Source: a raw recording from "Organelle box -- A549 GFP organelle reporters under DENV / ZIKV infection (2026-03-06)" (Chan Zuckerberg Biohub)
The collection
Live A549 human lung adenocarcinoma cells, each well carrying one GFP-tagged organelle marker, were imaged in 3D every 6 h on a spinning-disk confocal, in two uninfected wells, one Dengue-virus well and one Zika-virus well per marker. It allows organelles to be compared with and without infection.

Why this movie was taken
It is one uninfected control field, from well A3; nobody chose it for what it shows. Left panel: GFP-tagged VPS35, a marker for retromer / endosomes, as a maximum projection that may not span the cells' whole depth, reduced in size and shown with gamma 0.7; the brightest parts can saturate. Right panel: the same field in label-free phase, reconstructed from brightfield, one plane only. There are four frames, at 0, 6, 12 and 18 h after the first; scale 0.353 µm per pixel. Contrast is fixed, with no added correction for bleaching, drift or focus. Cells can move, divide or detach unseen between frames. No nuclear or membrane channel is shown. Fields of one well may overlap and are not independent replicates.

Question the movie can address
In uninfected cells, how do the VPS35 signal and the cells' number, shape and arrangement compare across the four time points?

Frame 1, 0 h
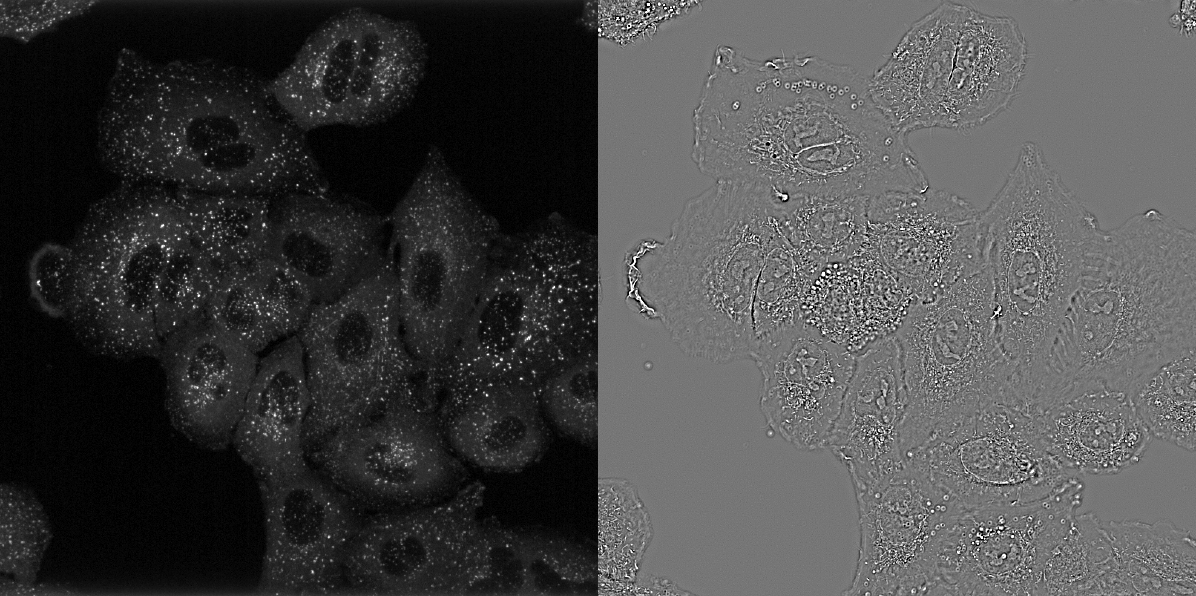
These uninfected A549 lung epithelial cells are constantly sorting what they take up. VPS35 is the core scaffold of retromer, which assembles from the cytosol onto endosomes and, with partner proteins, helps pull receptors and transporters into tubules bound for the Golgi or plasma membrane, sparing them from lysosomal degradation. GFP-VPS35 therefore reports both a membrane-bound pool and a free cytosolic pool. This well provides the baseline for asking whether dengue or Zika virus disturbs that system, and the 6 h steps will reveal population changes but not the movement of individual endosomes.

At the start, roughly twenty cells form a cohesive but incomplete epithelial sheet, with open substrate to spread into. Retromer occupies many discrete puncta above a cytosolic haze, while nuclei exclude most of the marker; spots over nuclei probably lie above or below them in the projection. Endosome arrangement differs between neighbours: some cells gather puncta beside the nucleus, probably around the microtubule-organising centre, while broad, flat cells scatter them outward. At the upper edge lie two pairs of nuclei, and phase shows a line between the members of each pair, so each is either a binucleate cell or two tightly apposed cells. In phase one central cell is packed with refractile granules, possibly lipid droplets or vacuoles; it contains two marker-poor nuclei with retromer puncta crowded between them, so it too is binucleate or a close pair. A row of round vesicles lies near a spread cell's margin, perhaps macropinosomes. No cell is clearly rounded for mitosis.

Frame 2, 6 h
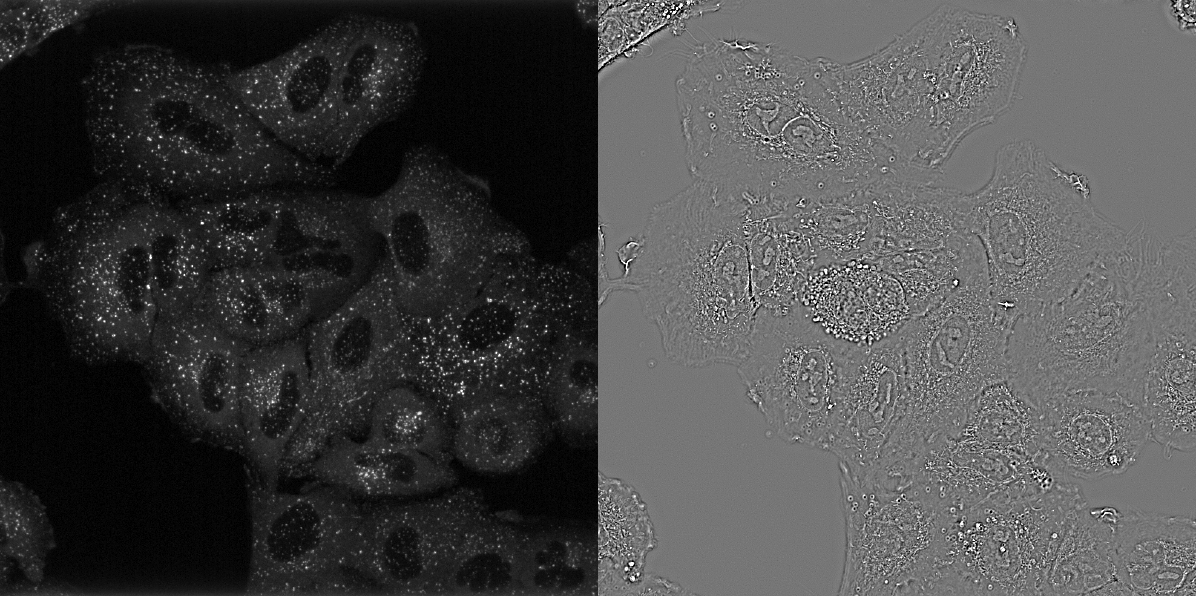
The epithelial cells spread and tightened their contacts while retromer kept its punctate, endosomal pattern; the share of the field they cover rose from about 59% to 63%. The two upper groups now share a longer border, and the peaked cell at the sheet's right edge has broadened, consistent with lamellipodial crawling into open substrate.

Two cells appear to have divided unseen. Near the lower part of the sheet, two smaller cells with compact juxtanuclear retromer clusters occupy the area held by one cell with a large oval nucleus; its daughters probably regathered endosomes around their centrosomes. In the centre, a cell that had one smooth oval nucleus now shows two irregular marker-free bodies. Phase puts a thin boundary between them and nucleolus-like bodies on each side, so these are more likely two misshapen nuclei, in daughter cells or in one binucleate cell, than vacuoles.

At the upper right, the seam between the paired nuclei continues as a thin marker-poor line toward the free edge, suggesting two closely apposed cells rather than one binucleate cell. The granule-packed cell barely changed its footprint, so it shows no sign of contraction, and it keeps both nuclei with retromer between them.

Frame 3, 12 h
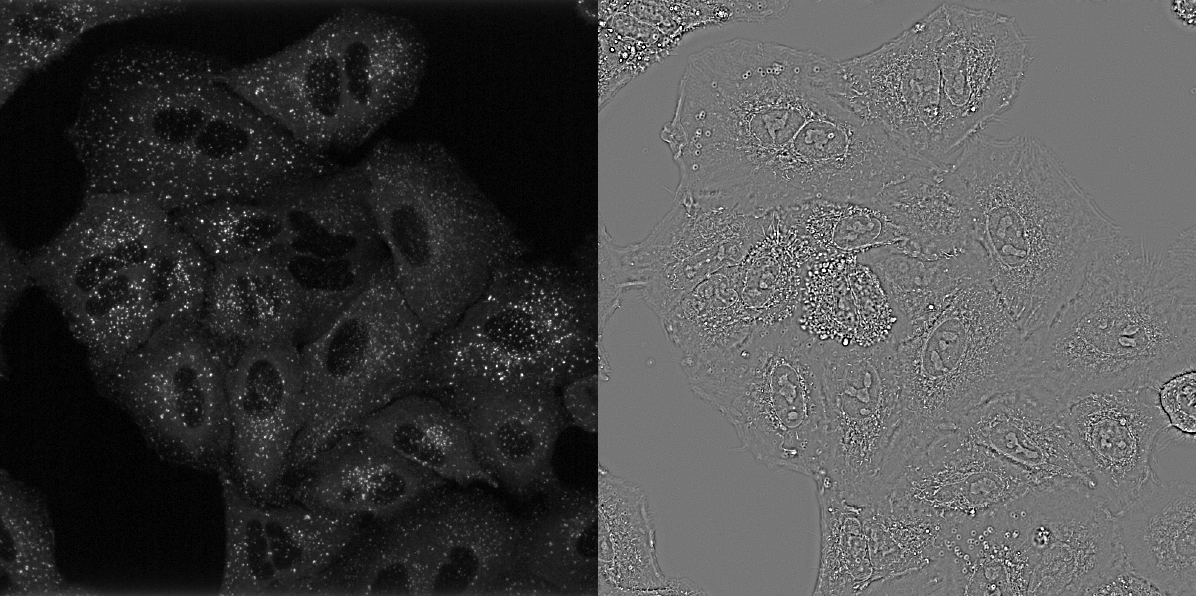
The epithelial cells keep spreading, now over about 68% of the field, and the sheet's cell cycle appears to continue while retromer stays punctate. At its left edge, two nuclei lie where a single elongated nucleus was, each bordered by retromer puncta; that cell probably divided unseen, although a binucleate cell is possible without a membrane marker. The same happened at the sheet's lower free edge, where one broad nucleus has been replaced by two facing each other across a narrow strip of cytoplasm. At the right margin, a previously flat cell has rounded up with a sharp phase outline, consistent with mitotic rounding, though detachment could look the same.

The two presumed daughters lower in the sheet have flattened but keep juxtanuclear endosome clusters. Their rounded neighbour has spread too, and the formerly peaked cell now has a broad, arced front. On the left, the thin process that had reached the sheet from a neighbour beyond the field has widened into a broad bridge.

The granule-packed cell has become narrower without losing much area, and phase now shows a clear line between its two nuclei, with retromer along it; it is changing shape, not dying. Beside it, the two irregular marker-free bodies persist with the phase boundary between them, so they are lasting nuclei rather than transient vacuoles. The seam at the upper right still follows the gap between the nuclei and does not settle whether they share a cell.

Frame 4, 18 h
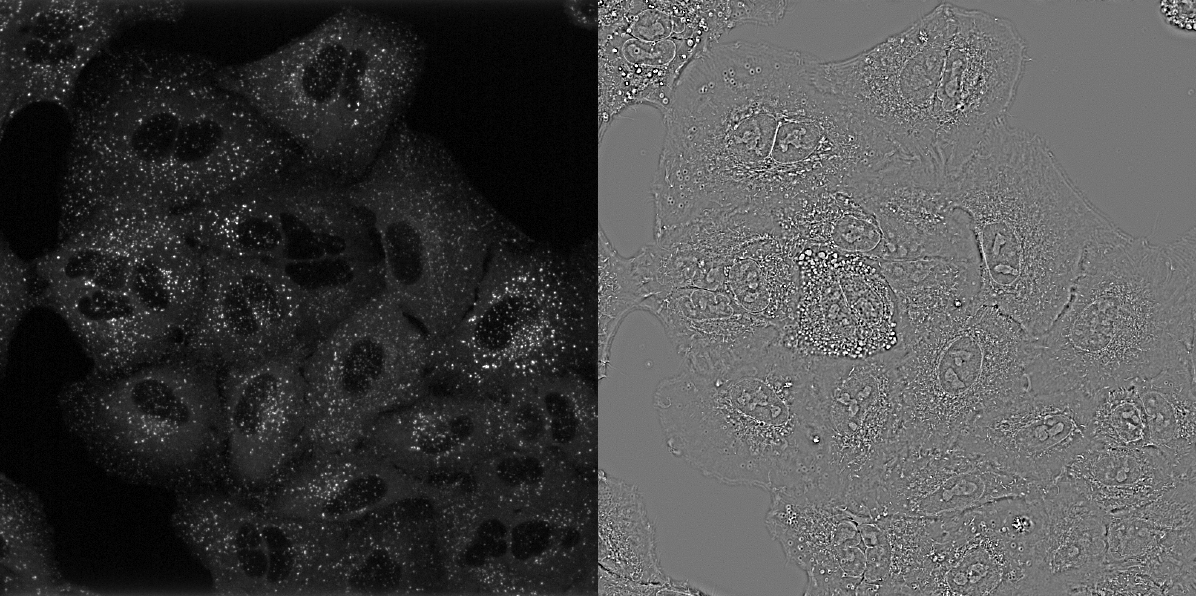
The sheet is still growing and closing its gaps, now covering about 73% of the field, and retromer stays on discrete endosomes throughout. The fate of the cell that had rounded at the right margin is uncertain: where it and one flat neighbour were, three nuclei now lie, two of them close together in small adjoining cells. One division fits best, but those two nuclei lie inward of where the cell rounded, and cells could have crossed the field edge between frames. The upper-left group has now met the main sheet, enclosing the bare substrate between them.

At the lower-left free edge, one cell has pushed a broad lamella outward and turned its nucleus. Its retromer endosomes, spread around the nucleus at 12 h, again cluster on a side facing open substrate, as they did at 0 h, so this is a shifting arrangement rather than a first polarisation. It may follow the centrosome, which in other migrating cells reorients toward the leading edge [PMC7593626]. The bright cell on the right also gathers its puncta closer to the nucleus.

The granule-packed cell remains attached and is about a third larger in outline, further evidence against death. Phase boundaries now run beyond the nuclei in the central pair and in the left-edge pair, favouring completed division in both. The upper-left paired nuclei, by contrast, keep only the line between them, inside one ring of perinuclear organelles, so a binucleate cell is at least as likely as two. Endosome layout therefore varies considerably without infection.

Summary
Retromer, built on VPS35, assembles on endosomes and helps rescue receptors and transporters from lysosomal degradation, sending them to the Golgi or plasma membrane. In these uninfected A549 cells its marker stayed on discrete puncta above a cytosolic haze from 0 to 18 h, while the cells rearranged around that system. At 0 h about twenty cells formed an incomplete sheet with open substrate. By 6 h the upper cells shared a longer border, one lower cell had probably become two daughters with compact juxtanuclear retromer clusters, and one central nucleus had become two. By 12 h the lower daughters had flattened, single nuclei at the left edge and at the lower free edge had each become two, and a right-margin cell had rounded up. By 18 h three nuclei lay where that cell and a neighbour had been, so the rounding was possibly mitotic, and the upper-left group had met the sheet. Growth, crawling and spreading thus continued without visible collapse of the retromer compartment. Mitosis itself, apart from that possible rounding, fell between frames.

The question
The movie answers it partly. All four frames show punctate VPS35 with large, lasting differences between cells in puncta brightness and layout, and no uniform shift across the sheet: detected puncta stayed at about 48–54 per 1,000 µm² of cell area, and typical cell brightness barely changed. Cell number appears to rise: two nuclei doubled by 6 h and two more by 12 h, and one further division by 18 h is possible. Unclear borders, binucleate cells and cells crossing the field edge prevent an exact count. The covered area grew from about 59% of the field to 63, 68 and 73%, partly because cells entered from outside. Spreading thins cells, so a fainter haze or more dispersed puncta need not mean less VPS35. Another field of this well and one of the second uninfected well also filled in while staying punctate. Six-hour steps cannot follow endosomes, and a few fields cannot define the normal range or a viral effect.

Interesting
1. One central cell had an oval nucleus at 0 h but two irregular marker-free bodies from 6 to 18 h, with few bright puncta. A phase boundary between them and nucleolus-like bodies on both sides point to two nuclei after a division; their lobed outlines could mean imperfect chromosome segregation. Confidence is moderate for two nuclei, low for the cause of their shape. A DNA and membrane stain with imaging every few minutes would decide.

2. The granule-packed cell stayed attached for 18 h and held two nuclei from the start, with retromer puncta between them. It may be a binucleate cell, or a close pair, storing lipid or carrying swollen endolysosomes rather than dying. Survival over this period is fairly certain; granule identity is not. Lipid and lysosome dyes, with a membrane marker and a viability probe, would test this.

3. The right-hand cell kept unusually bright puncta and drew them closer to its nucleus by 18 h, while neighbours stayed dim. This could reflect reporter expression, endosome load or thickness. The difference is clear, its cause unknown. Quantitative 3D imaging with endogenous VPS35, EEA1 and centrosome staining, plus a cargo-recycling assay, could separate these.

